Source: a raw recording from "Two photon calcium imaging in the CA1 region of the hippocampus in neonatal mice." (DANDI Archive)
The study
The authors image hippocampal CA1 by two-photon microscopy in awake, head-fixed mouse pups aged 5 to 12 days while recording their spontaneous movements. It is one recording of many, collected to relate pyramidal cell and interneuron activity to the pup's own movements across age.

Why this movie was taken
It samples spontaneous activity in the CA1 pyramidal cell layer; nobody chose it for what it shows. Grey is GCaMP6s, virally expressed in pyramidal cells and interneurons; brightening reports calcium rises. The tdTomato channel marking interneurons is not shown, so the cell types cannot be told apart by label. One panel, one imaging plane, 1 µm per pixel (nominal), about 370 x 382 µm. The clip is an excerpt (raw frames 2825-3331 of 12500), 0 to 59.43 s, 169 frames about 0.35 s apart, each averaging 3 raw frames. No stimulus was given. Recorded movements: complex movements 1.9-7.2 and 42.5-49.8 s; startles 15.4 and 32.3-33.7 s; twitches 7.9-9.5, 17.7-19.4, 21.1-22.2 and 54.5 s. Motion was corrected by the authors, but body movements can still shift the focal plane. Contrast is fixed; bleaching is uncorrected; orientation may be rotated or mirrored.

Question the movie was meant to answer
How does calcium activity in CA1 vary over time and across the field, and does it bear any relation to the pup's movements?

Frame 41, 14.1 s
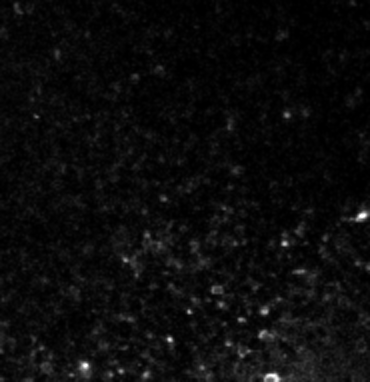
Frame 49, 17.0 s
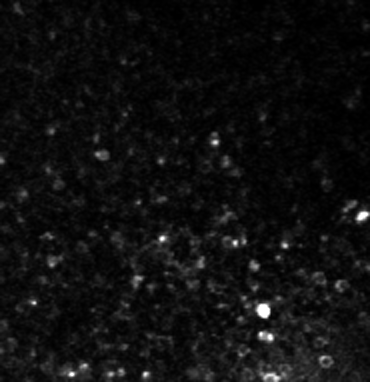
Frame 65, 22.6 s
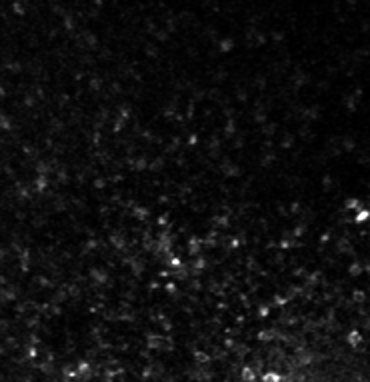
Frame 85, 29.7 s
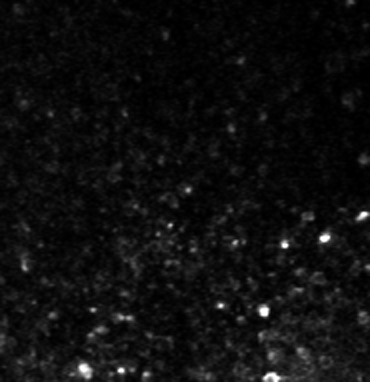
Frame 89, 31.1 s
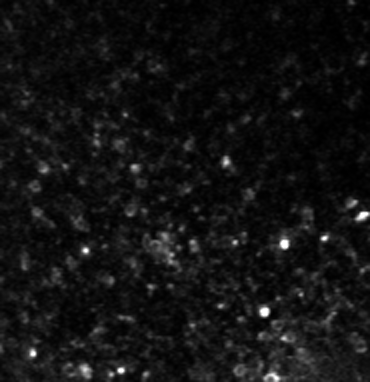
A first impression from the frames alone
The border rim cell bursts within about half a second of the end of both complex movements. Seen: the rim cell fills at about 7.8 s, some 0.6 s after the first complex movement ends (7.2 s), and partly fills at 50.2-50.9 s, some 0.4 s after the second ends (49.8 s). Most of the layer is quiet both times, although some neighbours rise with it at 50.9 s. It is a plain ring through the large recruitments at 29.7-35.4 s. The notes link the first event only to a twitch at 7.9 s. Inference: this could be an offset-responsive cell, perhaps an interneuron whose firing accompanies or helps impose the post-movement lull. From general knowledge, GABAergic neurons with extensive dendrites often lie at layer borders, but identity here is a guess. It did not burst after the startle period ended at 33.7 s, so any link would be specific to complex movements. Two events only.

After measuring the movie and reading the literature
Edge neuron's bursts not shown to mark movement endings
One bright neuron at the image edge lights up shortly after both long movements of a newborn mouse end, but four of its six rises in that minute, including its second largest, come at other times, so it is not shown to signal the end of movement.

What cannot be tested comes first. The clip holds only two complex-movement offsets, 507 of 12500 raw frames, no tdTomato, and the cell leaves view during parts of both movements. No claim beyond this one cell is possible.

Seen: a large neuron cut by the lower border bursts at 7.8 s. Its body and nucleus saturate, its processes light up, and the signal fades over about six seconds. A small rise follows at 50.2-50.6 s. Complex movements end at 7.2 and 49.8 s, so both reported timings are right: 2 of 2 offsets. Lateral shift is under half a pixel. Averaging three frames could not create these events, but blurs their order.

Yet only 2 of the cell's 6 rises follow such an offset. The cell was described as a plain ring from 29.7 s; it had in fact just burst at 28.65-29.0 s, over three seconds from any labelled movement, and was still decaying. After removing gamma and background, that burst is 1.05 over baseline, against 0.48 at 50.2 s and 0.35-0.38 for rises at 15.6, 20.2 and 37.9 s. A five-SD detector accepts 7.8 and 29.0 s, not 50.2 s. The first burst is also within one frame of a twitch at 7.9 s.

In this pup's other clip the same field is displaced 16 pixels. A dendrite-bearing cell at the matching place, probably the same one (inferred), bursts three times with no complex movement present. Two of the three lie near twitches, but P = 0.087, so twitch tuning is not shown.

Across the field, 11 and 9 of 343 cells start after the two offsets (null 15.1), none after both. Two other pups show no excess. This argues against a common offset response, not against one rare cell.

Against my reading: rises after both offsets have a chance of 0.006-0.021 after correction for movement class, or 0.04-0.08 with a looser window, with choice of cell uncorrected. Population brightness also dips after both offset bursts (11.5 to 10.2; 10.6 to 8.9). Most of the decline came earlier, however, and after the 29.0 s burst brightness rises from 11.2 to 16.6, so the lull idea is not supported.

I commit to coincidence in an intermittently active neuron, about 75% likely; the cause of its bursts is untested. The nearest paper opened, PMC9363116, uses these recordings, aligns activity on movement onset and counts immobility-associated cells; passages read contain no offset analysis. Nothing established here is left as new.

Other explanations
These overlap and do not sum to one.
1. Twitch or startle response (part account): about 30%. For: 7.78 s is within one frame of the 7.9 s twitch; 15.6 s follows the 15.4 s startle; 2 of 3 bursts in rec_15974730 are near twitches. Against: that 2 of 3 has P = 0.087; no strong burst at the 32.3-33.7 s startles or the 17.7 and 54.5 s twitches.
2. Complex-movement offset cell: about 8%. For: 2 of 2, P as above. Against: the 29.0 s burst, weak second event, cell out of view during parts of both movements.
3. Focus shift as the pup relaxes: under 5% for the first event (nucleus and processes fill, 6 s decay, no lateral shift), about 15% for the second. Axial shift was not measured directly.
4. The burst helps impose the lull: about 3%. For: global mean (rows 0-359) does fall after both offset bursts, 11.5 to 10.2 in 2 s and 10.6 to 8.9 in 2 s. Against: most of the decline came earlier (full-field 23 to 13 before 7.8 s; 19 at 44.2 s to 11 by 47.4 s; flat near 10 in the 3 s before 50.2 s), and after the 29.0 s burst the mean rises from 11.2 to 16.6. No causal test is possible.
5. GABAergic identity: cannot be tested without tdTomato.

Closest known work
Nearest: PMC9363116 (opened, passages). Same: this dataset; pyramidal cells and interneurons activated after movement before P9, and immobility-associated cells. Differs: population level, aligned on movement onset. Left as new: nothing established, since a single offset-tuned cell is not shown here.
PMC7486410 (opened, passages): adult early-born GABA cells, 9/9 recruited in locomotion, 8/9 in synchronous events at rest. Differs: adult, not offset.
PMC6428725 (opened, passages): adult CA1 oriens/alveus interneuron somata and dendrites show calcium transients in locomotion and immobility. Differs: adult, no offset claim in passages read.
PMC10217913 (abstract only): somatosensory stimulation evokes early sharp waves in neonatal rats; fits movement feedback rather than offset.
No paper on movement-offset cells in neonatal CA1 appeared in the searches, which match titles and abstracts only.

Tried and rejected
Tests the claim needs but which cannot be run here: more complex-movement offsets for this cell (only two in the clip), tdTomato identity, causal effect on the population, and activity while the cell is out of view.
Run: population test, 343 ROIs: 11 and 9 cells start in the 1.05 s after the two offsets, null mean 15.1 (5-95%: 3-35); 0 cells at both, null mean 0.9. The same detector finds 70 cells at the first movement and 44 at the startle. Its border margin excluded the rim cell, and tested alone with it the rim cell's 50.2 s rise is missed, so it is insensitive to small rises. rec_15974682: 0, 1, 3, 5, 0 of 197 cells (null 8.0); rec_15974679: 1 of 170 (null 6.4). Those tests weigh against a common offset response, not against one rare cell.
Against my reading: corrected offset coincidence is still unlikely by chance (0.006-0.021), and global brightness falls after both offset bursts. The twitch alternative is not significant (P = 0.087).
Processing: the first burst is clipped by the display. Averaging 3 raw frames (0.35 s) cannot create the bursts but blurs order, so offset and twitch at 7.2-7.9 s cannot be cleanly separated. The excerpt of 507 of 12500 raw frames could itself produce a 2 of 2 pattern. Edge trimming cuts the cell in half. There is no projection.

